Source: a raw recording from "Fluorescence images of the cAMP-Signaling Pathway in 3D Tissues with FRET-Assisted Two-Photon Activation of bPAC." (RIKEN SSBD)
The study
The authors use 2pabPAC, the light-activated adenylyl cyclase bPAC fused to the two-photon antenna mTFP1, to try to aim cAMP production at chosen cells in 3D tissue. PKA activity is read with the FRET sensor Booster-PKA in MDCK cysts and mouse liver.

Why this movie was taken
It is one of several cyst recordings comparing local two-photon with whole-field one-photon light; others are controls lacking 2pabPAC or carrying its Y72L mutant. This live MDCK (dog kidney) cyst carries sensor and 2pabPAC. Left: sensor brightness (grey). Right: smoothed acceptor/donor ratio over the baseline median, shaded by brightness, blue 0.80 through cyan, green and yellow to red 1.35 or more; higher means more PKA activity. Channel identity is inferred. Two-photon imaging at 1040 nm; mean of 5 central planes 2 µm apart, so depth is lost; 0.166 µm/pixel. Frames every 20 s: 5 baseline (0-80 s), 20 after local two-photon stimulation (127-507 s), 10 after whole-field light, inferred blue (554-734 s). A black frame marks each pause, when light was presumably given; exact times, doses, targets and number of cells targeted are unknown. No motion or bleaching correction, so the ratio may drift slowly.

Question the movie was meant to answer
Does the PKA sensor ratio change after each kind of light, and if so where, how soon and for how long?

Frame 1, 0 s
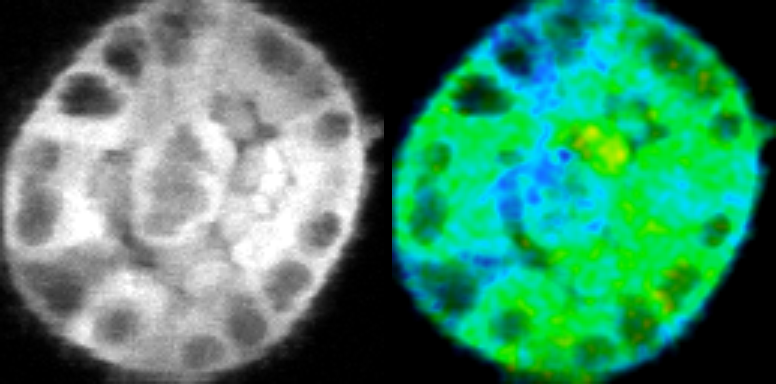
The cyst is a ball of MDCK kidney epithelial cells at rest, with PKA activity set by a balance of cAMP synthesis and breakdown. In such cysts the cells normally form one layer, basal side outward and apical side facing a lumen. Here the sensor fills the cytoplasm and is dimmer in round nuclei lined up near the outer, basal edge. The bright-rimmed central structure is more likely cells, or cell remains, than an open lumen: its interior is more than half as bright as the wall cytoplasm, whereas open lumens in sister cysts are much darker. MDCK cysts whose central cells are not cleared by apoptosis keep such filled centres (PMC4632301).

In known bPAC biology, light drives the enzyme to make cAMP, which frees PKA catalytic subunits. These phosphorylate Booster-PKA and raise its FRET ratio, while phosphodiesterases and phosphatases reverse the signal. The mTFP1 antenna should absorb two photons and pass the energy to bPAC, so the test is whether cAMP rises only in targeted cells or also reaches neighbours, for instance through gap junctions.

Before stimulation, most cells sit near the baseline ratio. Lower values around the centre and one upper sector, and a higher patch in the bright rim of the central structure, may reflect real differences in PKA tone, or background and weak signal. Wild-type bPAC's dark activity raises resting PKA signal in neurons (PMC8522238), so uneven 2pabPAC could contribute. Sensor brightness varies between cells, probably through expression, and does not itself report PKA activity.

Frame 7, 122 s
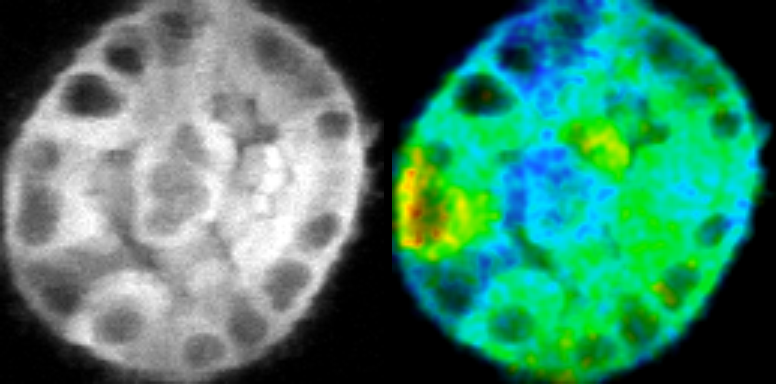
One cell, or possibly two adjacent ones, in the outer wall has switched on PKA, probably because the two-photon light was aimed there and its 2pabPAC made cAMP. The ratio there stayed near baseline through all five frames before the pause, then is about 0.18 higher in the first frame after it, so the response develops within the 47 s gap. Cell shape hardly changes. The sensor dims slightly there, about 4% more than in the rest of the cyst, which a true FRET rise can produce by quenching the donor. Sensor-only cysts without 2pabPAC show no such patch after their matching pause, which argues against a direct light effect on the sensor.

The rise covers about 200 square microns. It is strongest at the basal side around the nucleus (about 0.19) and weaker toward the centre (about 0.15). cAMP should cross a cell within seconds, so this gradient probably reflects localised light, phosphodiesterases or slow mixing of phosphorylated sensor.

The dim neighbour just below stays low, and no rise appears elsewhere, even in the cytoplasm bordering the active cell, so there is no sign yet of cAMP spreading through gap junctions. The high patch in the rim of the central structure persisted throughout baseline, so it is a stable difference, not noise.

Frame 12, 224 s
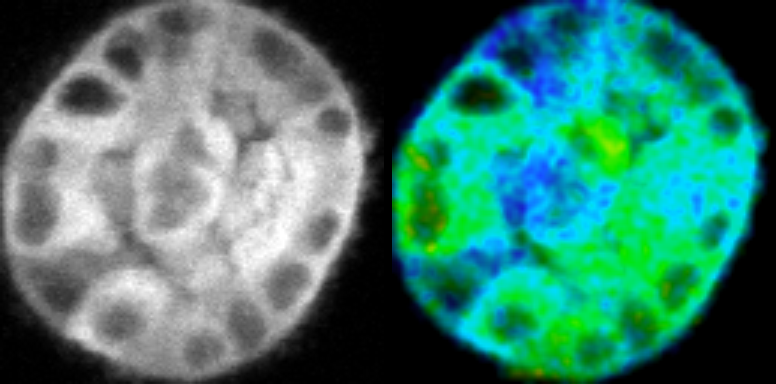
The activated cell is switching its PKA signal off again. Its ratio stays high for about 20 s, has lost about a fifth of its rise by 167 s, and keeps falling at a slowing pace, so that about half of the rise remains at 227 s. In neurons, currents driven by cAMP from a brief bPAC flash halve in about 10 s, while PKA sensor signal after a flash on a related cyclase takes minutes to recover (PMC8522238). The slow step here is therefore probably not bPAC shut-off or cAMP clearance alone, but also PKA re-inhibition and phosphatases resetting the sensor.

The inner cytoplasm recovers faster, keeping a little over a third of its rise, while the basal edge and nuclear region keep about half. This may be the remnant of the stronger initial response there, or slower dephosphorylation, though the dim nuclear signal is noisy.

The dim neighbour stays low and no delayed rise travels through the wall, so any cAMP leaking through junctions is too little to activate PKA detectably. Nor does PKA activation spread as it does in confluent MDCK sheets, where a calcium transient in one cell releases prostaglandin E2 and activates about 100 neighbours (PMC10945702). The far side of the cyst drifts slightly lower, as sensor-only cysts also do, which points to bleaching.

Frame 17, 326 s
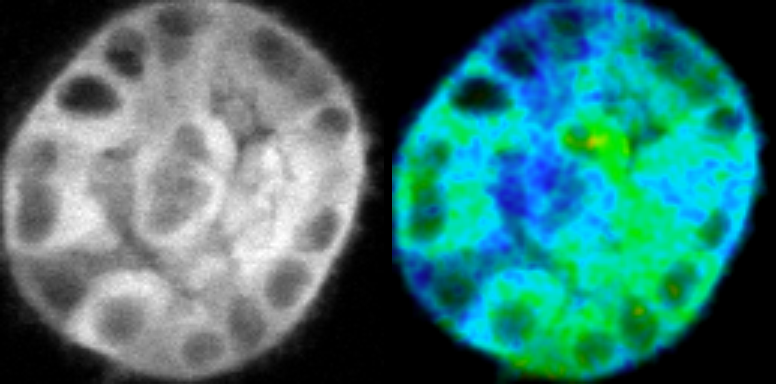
The activated cell is well on its way back to rest, but it has not quite arrived. Its excess over the rest of the cyst keeps fading without a plateau, from about half of the initial rise at 227 s to about a quarter by 287 s and a fifth at 327 s. One local pulse therefore gives a PKA response with a half-life near 100 s and a tail longer than three minutes. By now bPAC is probably long inactive and cAMP largely cleared, so the tail would mostly be phosphatases resetting the last phosphorylated sensor.

The remainder is clearer at the basal edge and over the nucleus than in the inner cytoplasm. The sensor is dim in nuclei, so some of the signal there may come from cytoplasm above and below, and it is weak evidence for a separate nuclear PKA lag.

The dim neighbour stays low and no other wall cell rises, so the response has not spread detectably. The high patch in the rim of the central structure flickers but persists, unlike the pulse, which suggests a standing difference in PKA tone or sensor background.

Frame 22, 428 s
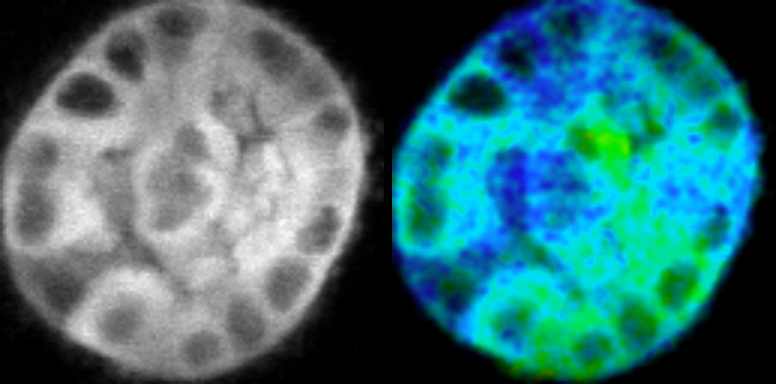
The activated cell now settles back to rest, leaving a slow drift across the whole cyst. The last of its excess falls from about a fifth of the initial rise to under a tenth, which can no longer be told from the noise. PKA signal from a single pulse has thus taken about five minutes to disappear. There is no second rise, so the pulse apparently did not set off lasting PKA activity, and cAMP synthesis and breakdown are probably back in balance.

The rest of the cyst slips lower by about 0.015 over these 100 s. Sensor-only cysts without 2pabPAC drift down in the same way, so this shared decline is more likely bleaching than falling PKA tone.

The faint excess over the nuclear region flickers, and unstimulated nuclei elsewhere in the wall look similar. This favours weak-signal bias or a standing difference over slow nuclear dephosphorylation.

The dim neighbour stays low and no other wall cell switches on, even five minutes after the pulse, so a slow, delayed spread of PKA activation also looks unlikely. The high patch in the rim of the central structure persists.

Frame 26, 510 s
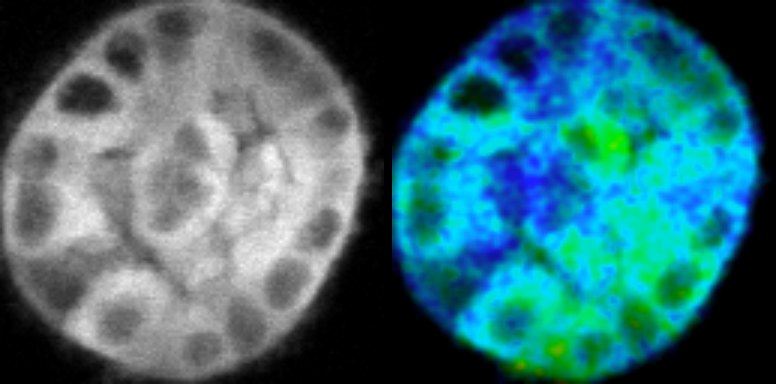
The cyst stays at rest, with no new PKA activation in any wall cell. The cell that answered the local pulse now shows no excess over the rest of the epithelium, and its nuclear region flickers without a trend. The pulse therefore left no visible second phase over more than six minutes, which suggests that cAMP breakdown and sensor dephosphorylation fully offset that one burst.

The dim neighbour stays low and the high patch in the rim of the central structure persists. The lower basal edge also stays slightly high, as it has since baseline. It drifts down a little less than its surroundings, so this is a standing regional difference, perhaps with weak-signal bias, rather than a response.

Silence in the other cells still has two readings: too little cAMP reached them, or they lack enough working 2pabPAC, PKA or sensor to respond. This interval cannot separate them. The resting level has slipped by about 0.08 since the start, much as in sensor-only cysts, so this drifted level is the fair comparison for any further response.

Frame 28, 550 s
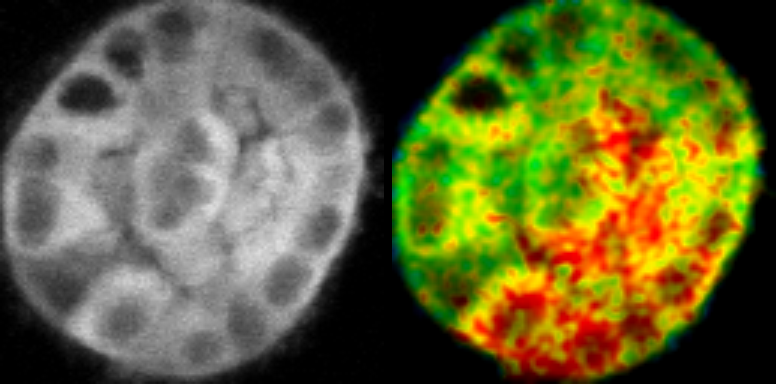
Whole-field light has switched on PKA across nearly the whole cyst, probably because it drives 2pabPAC to make cAMP in many cells at once. Between the last resting frame and the first after the pause, 47 s later, the ratio rises by about 0.29 throughout the wall and the central structure. Cell shape barely changes, but the sensor dims by about 9% in one step, far more than in sensor-only cysts. Donor quenching by a true FRET rise would do this, though some bleaching cannot be excluded.

The rise itself is fairly even, mostly 0.2 to 0.35. The highest ratios, in the lower wall and in cytoplasm around the central structure, largely follow areas already higher at rest; the high patch gains no more than average. The cell that answered the local pulse rises by about 0.24, more than it did to that pulse and as much as some cells never activated, so it remains responsive. Its dim neighbour gains as much as most cells and only looks low because it started low.

The earlier silence of these other cells therefore probably meant too little cAMP, not missing machinery, which supports local confinement of the first response. Gap junctions cannot be judged now, since every cell was presumably lit. Sensor-only cysts show no ratio change after their whole-field pause, so a direct light effect on the sensor is unlikely.

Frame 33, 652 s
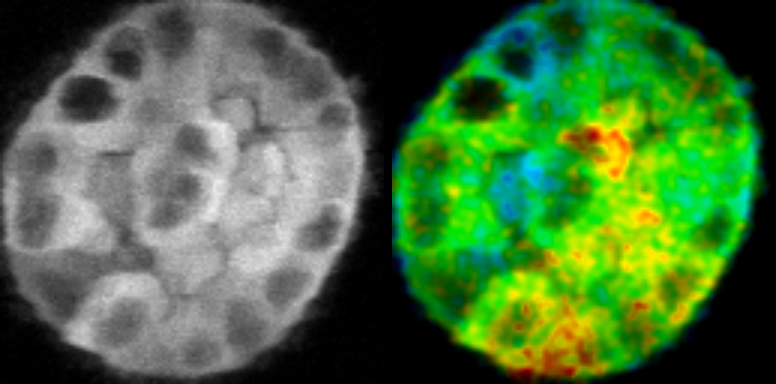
The cyst is switching its PKA signal off after the whole-field light, but not at the same pace everywhere. The ratio stays high at 574 s, starts falling by 594 s, is clearly lower across most of the wall by 614 s, and keeps sliding, with about 60% of the rise left at 654 s. The sequence resembles that after the local pulse but starts later: after 40 s the cyst has lost only about 6% of its rise, against a fifth for the single cell. A larger cAMP load could explain this, with bPAC shut-off, phosphodiesterases and phosphatases then acting as before. Cells without a lit neighbour may also lose some cAMP through junctions, but nothing here reports that.

An upper wall cell is already falling by 574 s, and the left part of the central structure and the far wall also recover quickly. The lower wall is slowest, still holding about three quarters of its own rise at 654 s when the far wall holds half. Because each region is compared with its own rise, this is a difference in recovery speed, from local cAMP load, phosphodiesterases or phosphatases, and not just a higher peak. The locally stimulated cell comes down with the wall, still responsive and reversible.

Inside the bright-rimmed central body, nucleus-like cores become more distinct, so movement or a focus change may add to the differences there.

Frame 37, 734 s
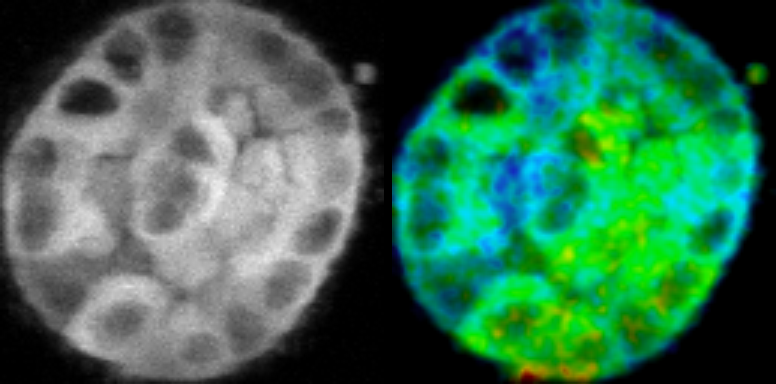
The cyst is completing most of its return to rest, about three minutes after the first frame following whole-field light. The ratio falls steadily until about 674 s and then more gently. It is still slipping at 734 s, with a little over a quarter of the rise left, so the final level is not known. The slowing fall is what bPAC shut-off, phosphodiesterases and phosphatases would give if they reset each cell on its own. Sensor brightness recovers slightly as the ratio falls, so at least part of the earlier dimming was reversible, as expected if it came with FRET.

The upper wall and the locally stimulated cell are now low. The lower wall and much of the cytoplasm on the inner, opposite side stay mildly raised, probably because of slower reset, with weak signal adding to the high values at the lower basal edge.

The high patch in the rim of the central structure falls with the rest of the cyst and remains above it, by much the same margin as just after the light. It thus shares the reversible PKA response but keeps a standing excess, whose cause is unknown. Beside it, nucleus-like cores are now distinct inside the central body, which fits cells rather than an open lumen. Together, the two responses support local then cyst-wide activation by 2pabPAC; sensor-only cysts show neither.

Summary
The MDCK cyst is an epithelial wall, nuclei mostly near its basal edge, around a centre that seems filled with cells rather than an open lumen. Each cell's PKA activity reflects cAMP synthesis against breakdown, and light should shift that balance through 2pabPAC. Through baseline (0-80 s), the ratio held steady apart from standing regional differences and a slight drift. In the first frame after local two-photon light (127 s), one wall cell, possibly two, showed a ratio rise of about 0.18. It stayed high for about 20 s, was half gone by 227 s and three quarters gone by 287 s, and could not be told from rest by about 430 s. No other wall cell followed, and the cyst then only drifted slowly lower until 507 s, as sensor-only cysts do. Whole-field light raised the ratio by about 0.29 almost everywhere by 554 s. It began falling around 594 s and had lost about 70% of the rise by 734 s. bPAC shut-off, phosphodiesterases and phosphatases probably produced both declines.

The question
The movie answers this clearly for ratio timing and place, and comparison cysts help with cause. After local light the ratio rises in one or two wall cells, within the 47 s between the last baseline frame and 127 s, and takes about 100 s to halve. After whole-field light it rises across nearly the whole cyst between 507 and 554 s, takes about 120 s to halve, and is still slipping at 734 s. Broad capability at 554 s makes the earlier silence of other cells good evidence for confinement. Two sensor-only cysts show no response to either light, so the signal depends on 2pabPAC. In the two 2pabPAC cysts whose file names give three targets, three areas respond, which supports targeting. The pauses hide exact onset, target positions and doses are unknown, and the Y72L mutant was not seen, so dependence on 2pabPAC's photochemistry and exact targeting accuracy remain untested here.

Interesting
1. The same cell recovers faster from the local pulse than from whole-field light: about 100 s after the first frame it keeps about half of the first rise but two thirds of the second. A larger cAMP load, bPAC staying active longer, or cAMP leaking into unlit neighbours after the local pulse could each explain this. Three other 2pabPAC cysts lean the same way, two of them only slightly, and doses were unequal, so confidence is low. Matched pulses on one cell and on the whole cyst, with and without a gap-junction blocker, would test it.

2. PKA recovery speed differs by region. The whole-field rise is fairly even, and peak levels mostly follow resting levels, but at 654 s the lower wall still holds about three quarters of its own rise and the far wall half. The pattern is measurable, the cause uncertain: cAMP load, phosphodiesterase or phosphatase level, or light delivery. 2pabPAC staining, phosphodiesterase inhibition and a phosphorylation-dead sensor would separate these.

3. Nucleus-like cores inside the central body become more distinct after whole-field light, and the centre changes structure faster than before it. Sister and control cysts show no such clear speeding up. This could be movement of enclosed cells, or fluid secretion, which cAMP drives in MDCK cysts (PMC3594167), but focus drift is as likely. Confidence is low. Use full z-stacks with an apical marker, unlit controls and a CFTR inhibitor.

